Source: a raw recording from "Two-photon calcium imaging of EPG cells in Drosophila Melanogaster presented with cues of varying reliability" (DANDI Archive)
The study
Head-fixed Drosophila walk on an air-supported ball with a visual stripe and/or wind as direction cues. It asks how cue reliability shapes the head-direction signal of EPG (compass) neurons, and how cues are combined and learned.

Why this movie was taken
It is one of many recordings under different cue conditions, not chosen for what it shows. Here a bright stripe rotates around an adult female (60D05/GCaMP7f) in open loop, regardless of her turns; its speed, direction and position are not in the file. GCaMP7f in EPG cells brightens with calcium. The protocerebral bridge runs across the frame; each half maps the full circle of directions. Top: fluorescence. Bottom: rise above each pixel's 20th percentile in this clip, where leftover brain movement also shows. Two-photon; each frame averages 2 volumes and all 12 planes, so depth is lost; 138 frames, about 0.22 s apart, 0 to 29.88 s. Rigid in-plane motion correction, smoothing, fixed contrast, no bleaching correction; view rotated 90 degrees, possibly mirrored; scale unknown. Ball heading is constant until about 8 s; from about 9-10 s the fly turns, mostly in the negative direction with reversals, reaching -430 degrees at 27 s (last value).

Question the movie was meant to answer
Where along the bridge is EPG activity, and does its position or brightness change over time while the stripe rotates and the fly is still or turning?

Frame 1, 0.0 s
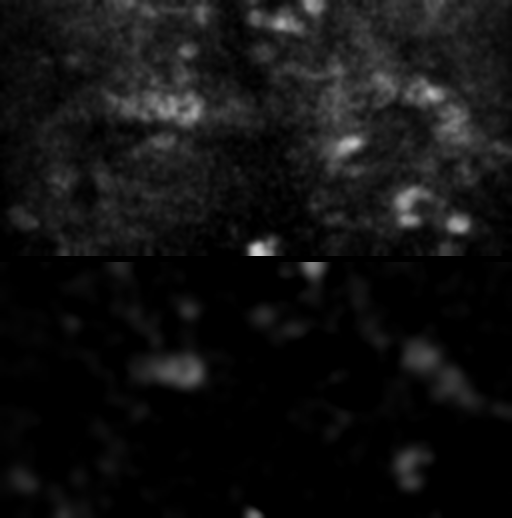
EPG neurons form the fly's compass. Each has dendrites in one wedge of the ellipsoid body and sends an axon to one glomerulus of the protocerebral bridge. In other work, local excitation and broad inhibition hold a single activity bump on the ring, and EPG projections copy it into both halves of the bridge. Self-motion signals normally shift the bump as the fly turns, while visual ring neurons anchor it to landmarks through plastic inhibitory synapses. Here the stripe rotates regardless of her turns, so the two sources can disagree. The test is whether the bump follows the stripe, follows her own movement, or weakens.

At the start her ball heading is constant, and the EPG axons already carry a localized signal: GCaMP7f calcium is raised in one stretch of each half, nearer the midline on one side and farther out on the other. That offset fits two copies of one heading, because the halves repeat the map in the same order across the bridge rather than as mirror images. The compact spots and the C-shaped profile away from the bridge are probably somata or neurites, and I would not read heading from them. One frame cannot show whether the bump is moving.

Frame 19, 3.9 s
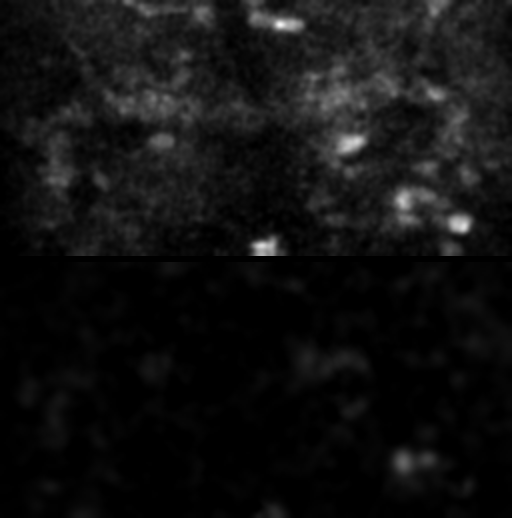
The compass signal moved while the fly's ball heading stayed constant, so her own turning cannot easily explain it. At first, EPG axons were active near the midline in one half and farther out in the other. By about 1.3 s both patches had almost faded, and by 2.0-2.6 s calcium was raised at the far outer end of the first half and near the midline of the second. From about 2.8 s this new bump glided: in the first half it crept from the outer end along the outer arm, while in the second it moved from the innermost glomerulus to the next ones out, peaking near 3.3 s and fading by 3.9 s. The two patches shift together, as two copies of one heading should, which brain movement would not readily produce.

The first relocation was too dim to follow. It could be a slide across the bridge or, because each half's two ends adjoin on the ring, a short wrap past those ends. The rotating stripe, acting through visual ring neurons, probably pulled the bump, though its position is unknown and spontaneous drift remains possible. Visual drive without matching self-motion may hold the bump only weakly. The C-shaped profile stayed bright throughout, supporting its exclusion from the heading readout.

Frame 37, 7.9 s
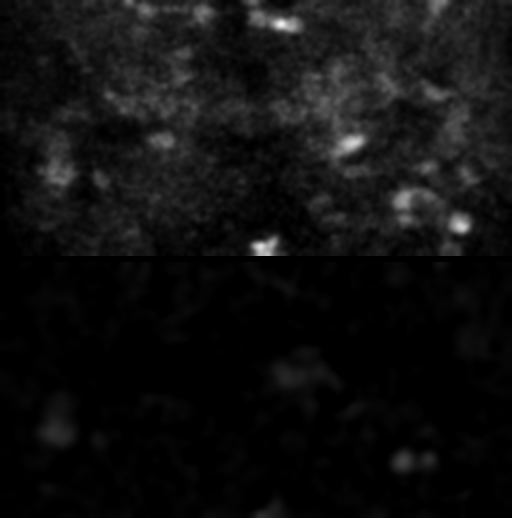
The compass bump returned near its 0 s position, then left again, all before the fly turned. From 4.1 s EPG calcium rose in both halves together, between the middle and the midline in one and well outward in the other. This continues the direction of the glide seen from 2.8 to 3.7 s, though the step across the first half's outer-middle glomeruli was abrupt and dim. Both patches then drifted slightly further the same way, dimmed from about 5.7 s and were gone by 7.0 s. By 7.9 s weak activity had re-formed at the first half's outer end and beside the second's midline, much as at 2.0-2.6 s.

The whole pattern repeats after about 5.5 s, which favours a periodic drive, probably the rotating stripe, over random drift, though two repeats are few. Every movement visible so far runs one way, and because each half wraps a circle, the dark interval before each return could hide the bump passing the junction of the map. That would suit a stripe circling steadily, but a return through faded activity cannot be excluded. The shared fades suggest bump strength itself varies, perhaps because the stripe passes where she sees it poorly, or because visual inhibition loosens the old heading before recurrent excitation builds the next.

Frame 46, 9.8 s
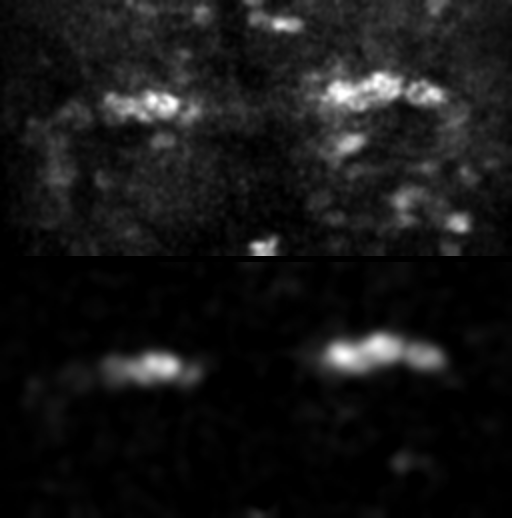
The EPG bump became much stronger and jumped to neighbouring glomeruli, around when the fly began to turn. From 8.1 s the weak bump was already gliding as it had about 5.5 s earlier: along the first half's outer arm, and outward from beside the midline in the second. By 9.6 s the first half's signal stretched from that outer arm into its middle, while the second's spread outward. By 9.8 s the outer arm was nearly dark, and bright signal filled several adjacent glomeruli in each half. The C-shaped profile and compact spots did not brighten, so this is not a global change.

The same jump occurred weakly near 4.1 s, before any turn, so its timing suits the stripe. What is new is strength, with the peak calcium rise more than doubling between 9.4 and 9.8 s. That surge probably reflects movement: in other work EPG bump amplitude is higher at higher rotational speed (PMC9729112), and angular-velocity-tuned P-EN neurons excite EPGs (PMC5440168). Stripe-driven gain or arousal remain alternatives.

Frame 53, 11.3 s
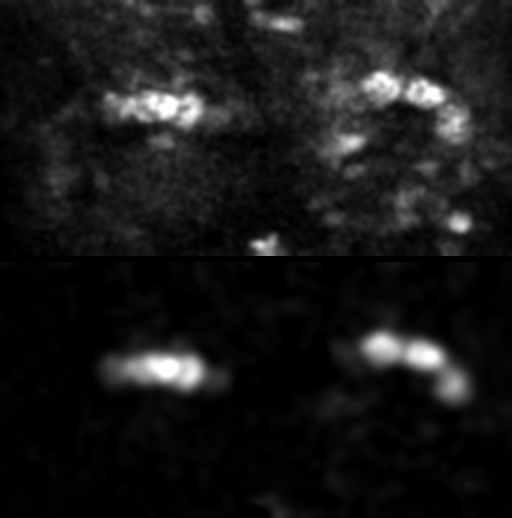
The EPG bump is now travelling as one continuous, strong packet. It keeps moving the way it slid by 9.8 s: toward the midline in the first half and outward in the second. In the second half the trailing inner glomerulus dims from 10.0 s and is nearly dark by 11.1 s, while the next outer one starts faintly at 10.5 s and is clearly active by 11.1 s. In the first half the inner edge strengthens and a faint patch appears beyond it. About three glomeruli stay active in the second half, so the bump shifts rather than widens.

This is what a ring attractor should do when excitation feeds its leading edge and inhibition silences its tail; P-EN input during turning probably contributes. The shift is roughly one glomerulus, nominally 45 degrees, in 1.5 s. Her ball record gives about 60 degrees per second of turning here, and a stripe circling once per 5.5 s would move almost as fast, so either source alone would predict about two glomeruli. The bump therefore lags both. It also dwelt at this position from 4.1 to about 6 s while she was still, so slow movement here may belong to the map or to what she can see. The frames cannot separate stripe and self-motion.

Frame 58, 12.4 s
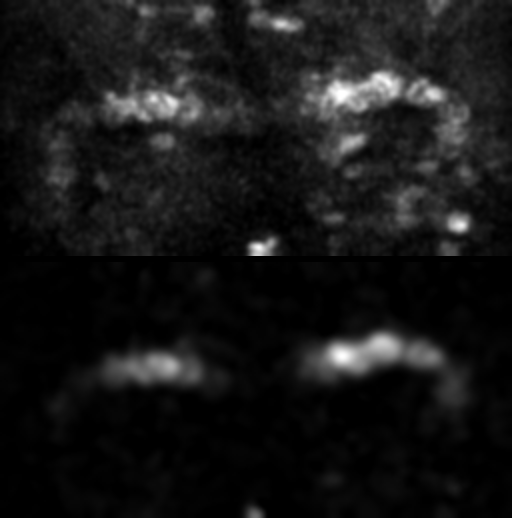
The EPG bump reverses. Until about 11.8 s it continues its slow drift, with the outermost active glomerulus of the second half and the inner edge of the first strengthening slightly. By 12.0 s, EPG axons in the second half's inner glomerulus, nearly dark at 11.1 s, switch on again; by 12.4 s they are the brightest, and the outer ones are weakening but still active. The first half agrees, its inner edge dimming as weak calcium appears along its outer arm. Because the newly active glomerulus adjoins the old patch, this looks like a slide back, at least one glomerulus in about 0.6 s and faster than the outward drift.

A stripe rotating steadily one way should not alone reverse the bump. Her ball record shows the negative turning stopping at about 12 s, so loss or reversal of the turn signal relayed by P-EN neurons probably contributes; the stripe recapturing a bump pulled away by self-motion is another possibility. The temporary broadening could be slow GCaMP decay on the side being left. The first half dims overall while the second holds its strength, an asymmetry I cannot explain.

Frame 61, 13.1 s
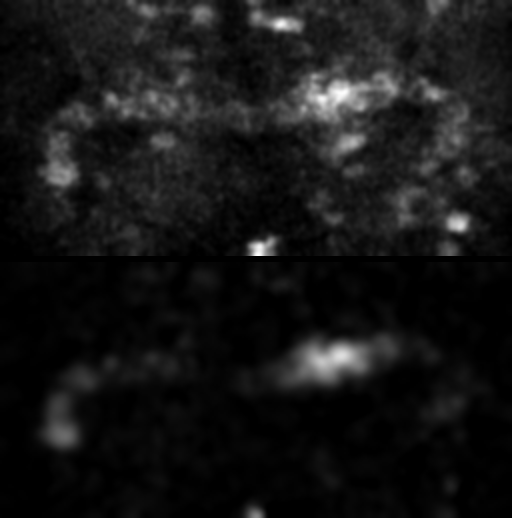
The EPG bump keeps sliding back, with calcium falling behind it and rising ahead in both halves. In the second half the outer glomeruli, still fairly active at 12.4 s, dim steadily to 13.1 s, while the peak shifts by about one glomerulus and its edge spreads toward the midline. In the first half the middle fades as the outer arm brightens, most strongly at its end by 13.1 s. This matched direction fits one heading signal moving on the ring, probably through excitation ahead and inhibition behind. The first half's peak jumps farther, perhaps because its intermediate glomeruli respond weakly.

The bump thus approaches its positions near 2-3 s and 8 s, another interval of about 5 s, which renews the case for stripe influence. Yet it slid back along its outward path, so one-way stripe tracking fits poorly. Her turning is paused between 12 and 13 s and only then goes the other way, so the bump moves at least one glomerulus with almost no measured turn. The second half stays much stronger than on earlier visits, perhaps reflecting movement.

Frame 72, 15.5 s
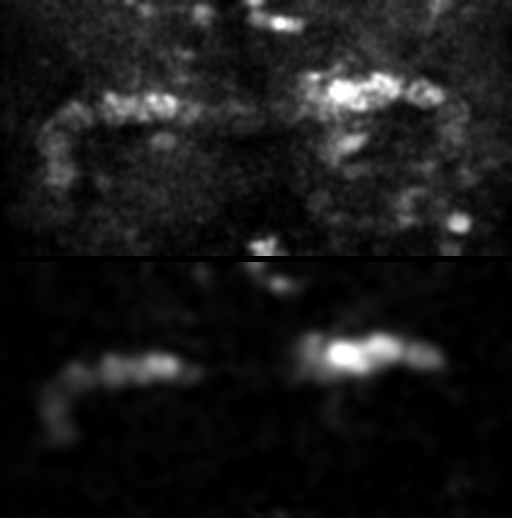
The EPG bump finishes its slide back, holds for nearly a second, then sets off outward again. By 14.0 s its two copies have sharpened: the first half's middle is silent while its outer end is about as strong as the second half's patch, so the earlier imbalance was partly temporary. The bump stays there until about 14.6 s, as recurrent excitation with broad inhibition would allow. By 15.0 s the second half's peak edges outward and the first half's outer end dims. By 15.5 s calcium fills the first half's middle and two farther glomeruli of the second, a faster step than the start. The faint outer arm may be lingering GCaMP signal.

This repeats the 9.6-9.8 s move nearly 6 s later, keeping periodic stripe drive plausible. The bump has retraced a path rather than clearly circled, so a steady one-way stripe is insufficient alone. Turning is not a sufficient account either: her ball turns back by nearly 70 degrees between 13 and 14 s, mostly after the bump has slid, and the bump then holds still. Negative turning resumes after 14 s, as the outward move restarts, so P-EN input may still help it along.

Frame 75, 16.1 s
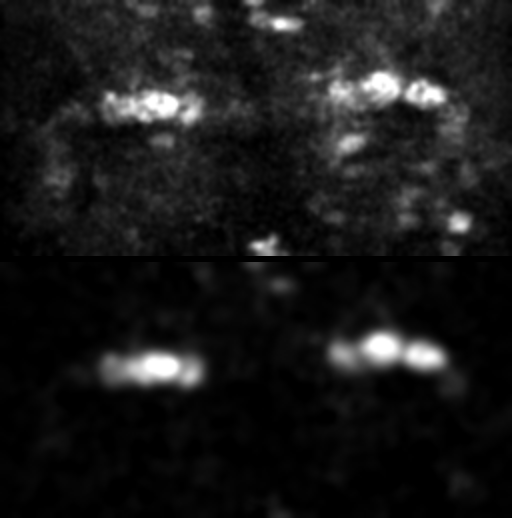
The EPG bump keeps moving outward as one strong packet, and its tail is now being silenced. In the second half, the glomerulus nearest the midline is nearly dark by 15.7-15.9 s. The peak passes to the next glomerulus out, a farther one brightens steadily, and a faint signal starts beyond it by 16.1 s. The first half matches: its outer arm fades within about 0.4 s, supporting lingering GCaMP signal or residual activity there, while its middle strengthens and a glomerulus closer to the midline switches on. Its copy is now about as strong as the other, so the earlier imbalance has largely gone.

The shift is roughly one glomerulus in 0.6 s. It closely matches the first strong cycle over the same glomeruli, near 9.8-10.5 s, and the slow drift that followed there lay farther outward. Speed therefore seems to depend on where the bump is: fast across these glomeruli, slow beyond them. Her turning was about 60 degrees per second both times, so this uneven pace need not come from P-EN input; uneven visual inhibition around the ring, or uneven sampling of the ring by the axons I can see, could produce it. P-EN neurons exciting the leading edge while shared inhibition clears the tail probably contribute to the travel itself.

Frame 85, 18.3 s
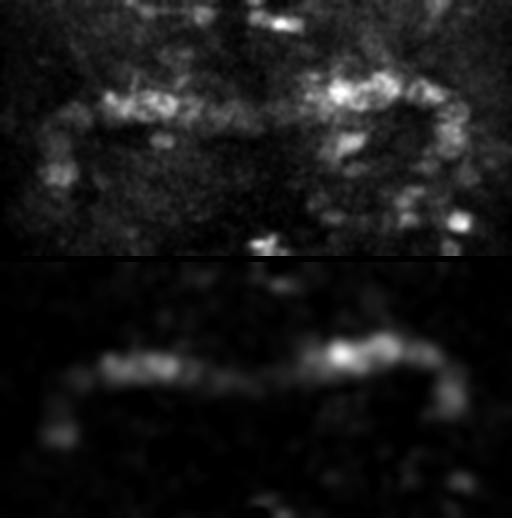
The EPG bump reaches about as far outward as it did near 11.8 s, then reverses and loses its sharp profile. Until 17.2 s, apart from a brief wobble near 16.5 s, calcium rises in the second half's outer arm and just inside the first half's old edge, while the second half's inner glomerulus fades. By 17.7 s that inner glomerulus is active again, and by 18.3 s it is the second half's peak, as the first half's outer end lights up.

Unlike the compact slide at 13 s, old and new positions now clearly overlap: the first half's middle persists, the second half's outermost arm stays lit while the glomeruli behind it fade, and faint signal spans the midline as both peaks weaken. Decay alone would not hold up that outermost arm. Because the outer end of one half and the inner end of the other adjoin on the ring, this looks like two routes at once: a main slide back and a weaker advance onward, perhaps because stripe and self-motion inputs conflict and inhibition selects no clear winner.

The reversals near 12 and 17.6 s are almost 6 s apart, like the outward steps, which favours a periodic input. Her ball is still turning in the negative direction here, only more slowly, so a reversed turn signal is unlikely to have started this slide.

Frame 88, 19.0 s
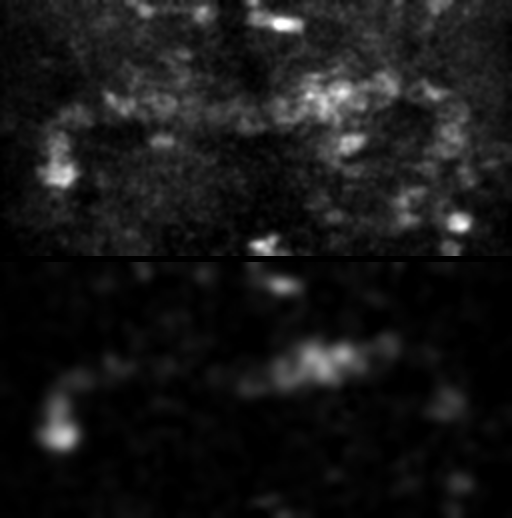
The EPG bump completes its slide back and regains a clearer profile, so the flattened activity at 18.3 s was largely a transition. In the first half, axons in the middle dim steadily and are nearly silent by 19.0 s, while the outer end brightens at each step. In the second half, calcium shifts by about one glomerulus toward the midline as the middle part of the half fades. The overlap was not just indicator decay: the second half's outermost arm and the first half's midline end both rose slightly until 18.5-18.8 s, after the glomeruli behind them had begun to fade. A weak onward branch of activity therefore ran alongside the stronger slide back.

Recurrent excitation with shared inhibition has probably selected the new heading over about 0.7 s, and both branches end at adjoining positions on the ring. The second half's copy remains broader and dimmer than at 18.3 s, and its outer arm retains a weak signal, so the winner is not equally sharp everywhere.

This position resembles that near 13.3 s, about 5.7 s earlier. That favours stripe timing. Her ball turns back only after about 19 s, so a turn reversal relayed by P-EN neurons explains this slide poorly, unless the ball and imaging clocks are offset.

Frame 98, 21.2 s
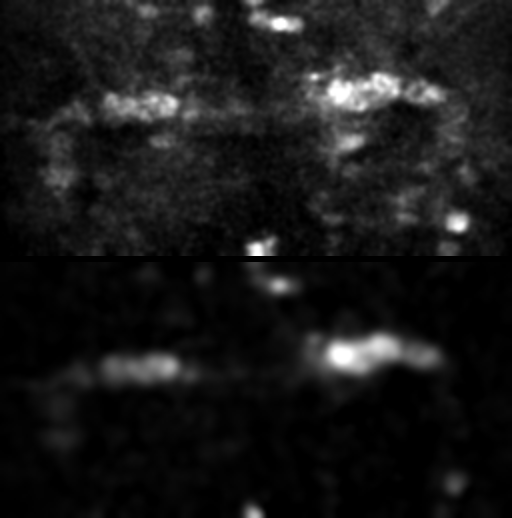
The EPG bump settles, holds, then sets off outward for a third time, slowly at first and then fast. By 19.4-19.6 s the remnants in the second half's outer arm are nearly gone, leaving a compact patch beside the midline and a bright outer end in the first half, as expected if shared inhibition finishes clearing the losing heading. From about 20.1 s calcium creeps along the first half's outer arm toward its middle while the second half's peak edges outward and strengthens. Between 20.7 and 21.2 s the pace jumps: the first half's middle lights up as its arm nearly darkens, and the second half recruits one or two farther glomeruli.

The three fast outward steps, near 9.7, 15.3 and 21 s, are spaced about 5.7 s apart, and the weak step at 4.1 s, before she turned at all, falls 5.5 s before the first. One clock thus seems to run through stillness and turning, which strengthens the case for the stripe acting through ring neurons. A slow creep then a jump would fit a visual input overcoming a self-sustaining bump. Her negative turning also resumes near 21 s after a pause, so self-motion may add to the jump, but the creep began while she was hardly turning.

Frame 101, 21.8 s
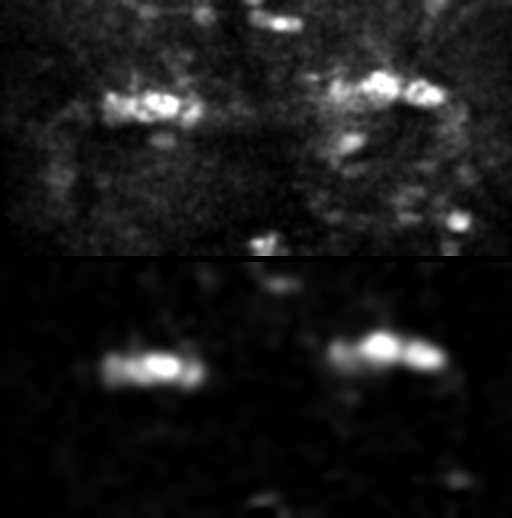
The EPG bump keeps moving outward as one packet, with the lead recruited while the tail is silenced. In the second half, the inner glomerulus that was brightest at 21.2 s dims at each step, the peak passes to its neighbor by 21.4 s, and the next glomerulus out becomes nearly as bright by 21.8 s. The first half agrees: its outer arm goes dark, its middle strengthens, and a glomerulus closer to the midline becomes clearly active. About three glomeruli stay lit per half, so the packet shifts by roughly one glomerulus without spreading, as local excitation with shared inhibition would allow.

This closely repeats 15.5-16.1 s, about 5.7 s earlier, including the speed and the first half catching up in brightness. Because that imbalance recurs at the same bump position, it probably reflects differences in labelling or response between glomeruli. The repeat favours stripe timing, though periodic turns relayed by P-EN neurons remain possible.

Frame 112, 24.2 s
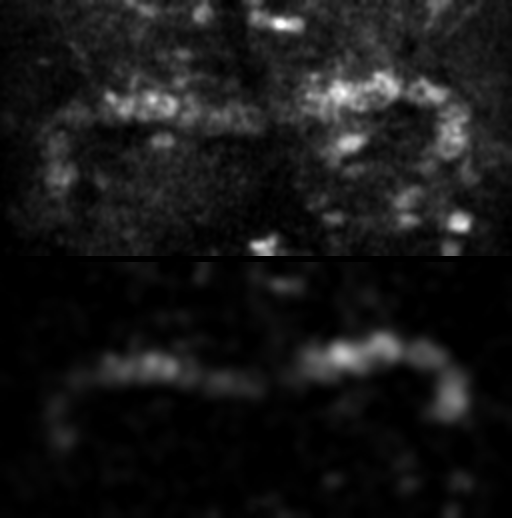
The EPG bump reaches its outward limit again, then loses its sharp profile as activity spreads around the ring. After a brief wobble at 22.2 s, axons in the second half's outer arm switch on by 22.7 s and strengthen to 23.1 s, as faint calcium appears farther toward the midline in the first half. The second half's inner glomerulus rekindles from 23.3 s, matches its outer neighbour by 23.8 s and leads by 24.0 s. By 24.2 s both peaks have weakened, and nearly the whole bridge is faintly active.

This repeats the flattening at 18.3 s almost 6 s later, favouring periodic drive. The outermost part of the second half keeps brightening to 24.2 s while its inner neighbours fade, and the first half's midline end brightens with it, so indicator decay alone is a poor explanation. Because each half's two ends adjoin on the ring, the bump seems to split: most activity slides back, and a weaker part carries on around the circle. Stripe and self-motion inputs probably disagree here. Her negative turning is slowing but has not reversed until about 24 s, so reduced turning could weaken the bump, whereas a reversed turn cannot have begun the slide.

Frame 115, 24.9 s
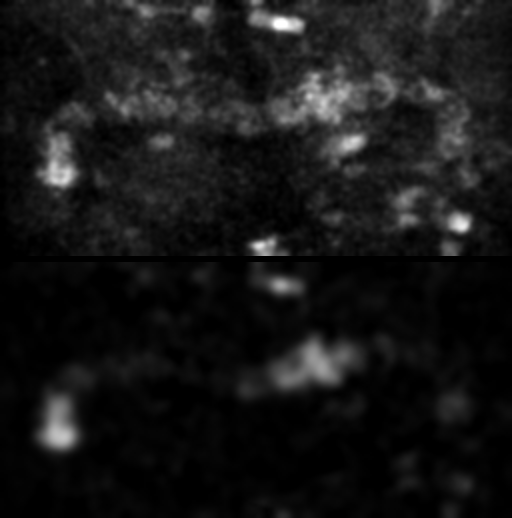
The EPG network resolves its spread-out activity into one heading again, within about 0.7 s. In the first half, calcium in the middle falls at each step until it is nearly silent, while the outer end rises from faint to the brightest part of the bridge. In the second half, the peak moves about one glomerulus toward the midline, and the outer part fades behind it. Recurrent excitation with shared inhibition is probably clearing the old heading.

Because the second half's peak moves inward, the main movement is a slide back; a bump that had wrapped around and kept going would move outward here. The weak signals at the second half's outer tip and beside the midline in the first adjoin the new position on the ring. The outer tip brightened while the glomeruli behind it dimmed, so it probably marks a weaker branch that carried on around the circle and is now merging with the bump's flank.

The collapse closely repeats 18.3-19.0 s, about 5.8 s earlier. That favours stripe timing. Her ball turns back between 24 and 26 s, roughly as this slide ends, so the turn follows the bump more than it leads it and may itself be evoked by the stripe.

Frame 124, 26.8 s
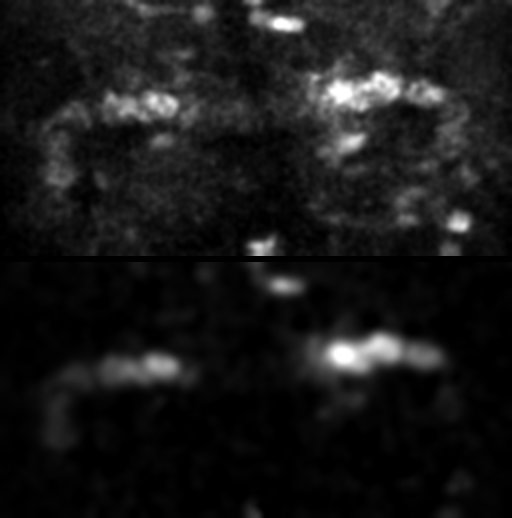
The EPG bump holds its heading for about a second, then makes its fourth outward step, again as a slow start followed by a jump. Until 25.7 s, axons at the first half's outer end and beside the second's midline stay active while the weak flanks clear, as recurrent excitation with shared inhibition would allow. By 26.2 s calcium creeps up the first half's outer arm and the second's peak edges outward. By 26.6 s the first half is dim along its length while the second is strong, and by 26.8 s its middle lights up as the second recruits two farther glomeruli. That dip fits weak responses in the intervening glomeruli.

The step comes about 5.7 s after the last, strengthening the case for stripe timing. Her turning does not match bump position in any simple way. Each strong outward excursion spans roughly 160 degrees on the ring and goes with 170-220 degrees of negative turning. The returns cover a similar span but go with only 30-80 degrees of turning back, mostly after the bump has moved. From 25 to 26 s she turns back about 50 degrees while the bump holds and then starts outward. Self-motion alone is therefore unlikely to set bump position, though it probably modulates it.

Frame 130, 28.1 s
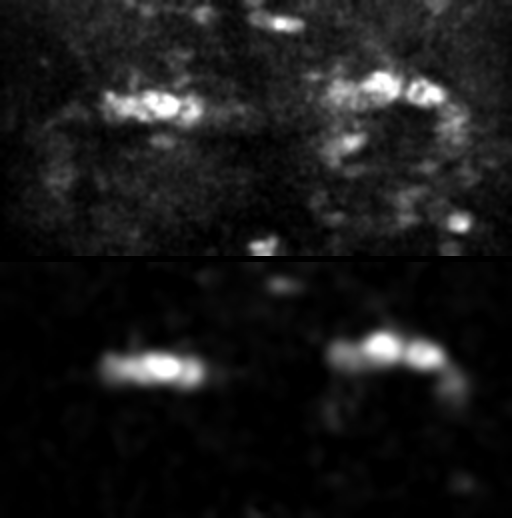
The EPG bump completes its fourth jump, then slows to a creep, still outward in the second half and toward the midline in the first. In the first half, the old outer arm is nearly dark by 27.3 s as the middle brightens and its inner neighbour switches on. In the second half, the peak passes to the next glomerulus out by 27.0 s. The packet then barely moves until about 27.7 s, when the outer arm starts to light faintly. It is clear by 28.1 s, as the innermost active glomerulus weakens.

Recruitment ahead and silencing behind again fit local excitation with shared inhibition. The first half catches up in strength as before, supporting glomerulus-specific differences in labelling or response.

The outer arm joins about 5.6 s after its last recruitment, close to the earlier cycle and consistent with stripe timing. Her ball record ends at 27 s, so turning cannot be compared with this creep.

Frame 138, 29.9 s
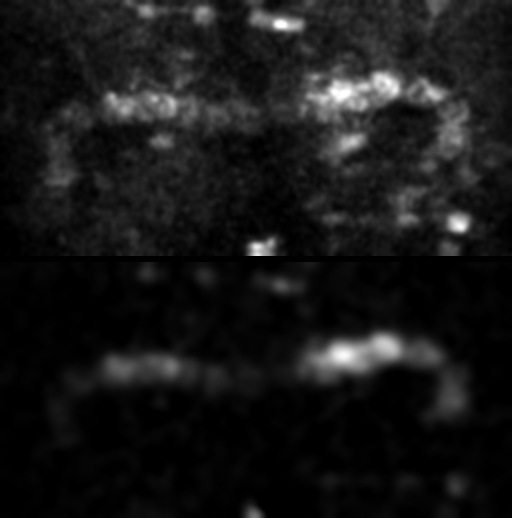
The EPG bump reaches its outward limit, then reverses for the fourth time, again with faint activity spreading around the ring. Until about 29.0 s, calcium rises in the second half's outer arm and just inside the first half's active stretch, while the second half's inner glomerulus is dim. By 29.2 s that glomerulus rekindles, and by 29.9 s it is the brightest, with signal starting still nearer the midline. Recruitment in that order fits a slide back for the main bump; a pure wrap should light the midline end first. The second half's outermost tip and the first half's inner glomeruli also brighten more than before, to about 29.0 s, so activity again pushes partly onward. The first half dims overall, again fitting weak responses in its intervening glomeruli.

This rekindling comes nearly 6 s after the last, at 23.3 s. Across the movie the pattern repeats about every 5.5-5.7 s, in stillness as well as in turning, so turning did not start the cycle; it coincides with a much stronger bump. Stripe timing is the likeliest pacemaker, with self-motion probably adding strength. Without stripe position or later ball data, that remains an inference.

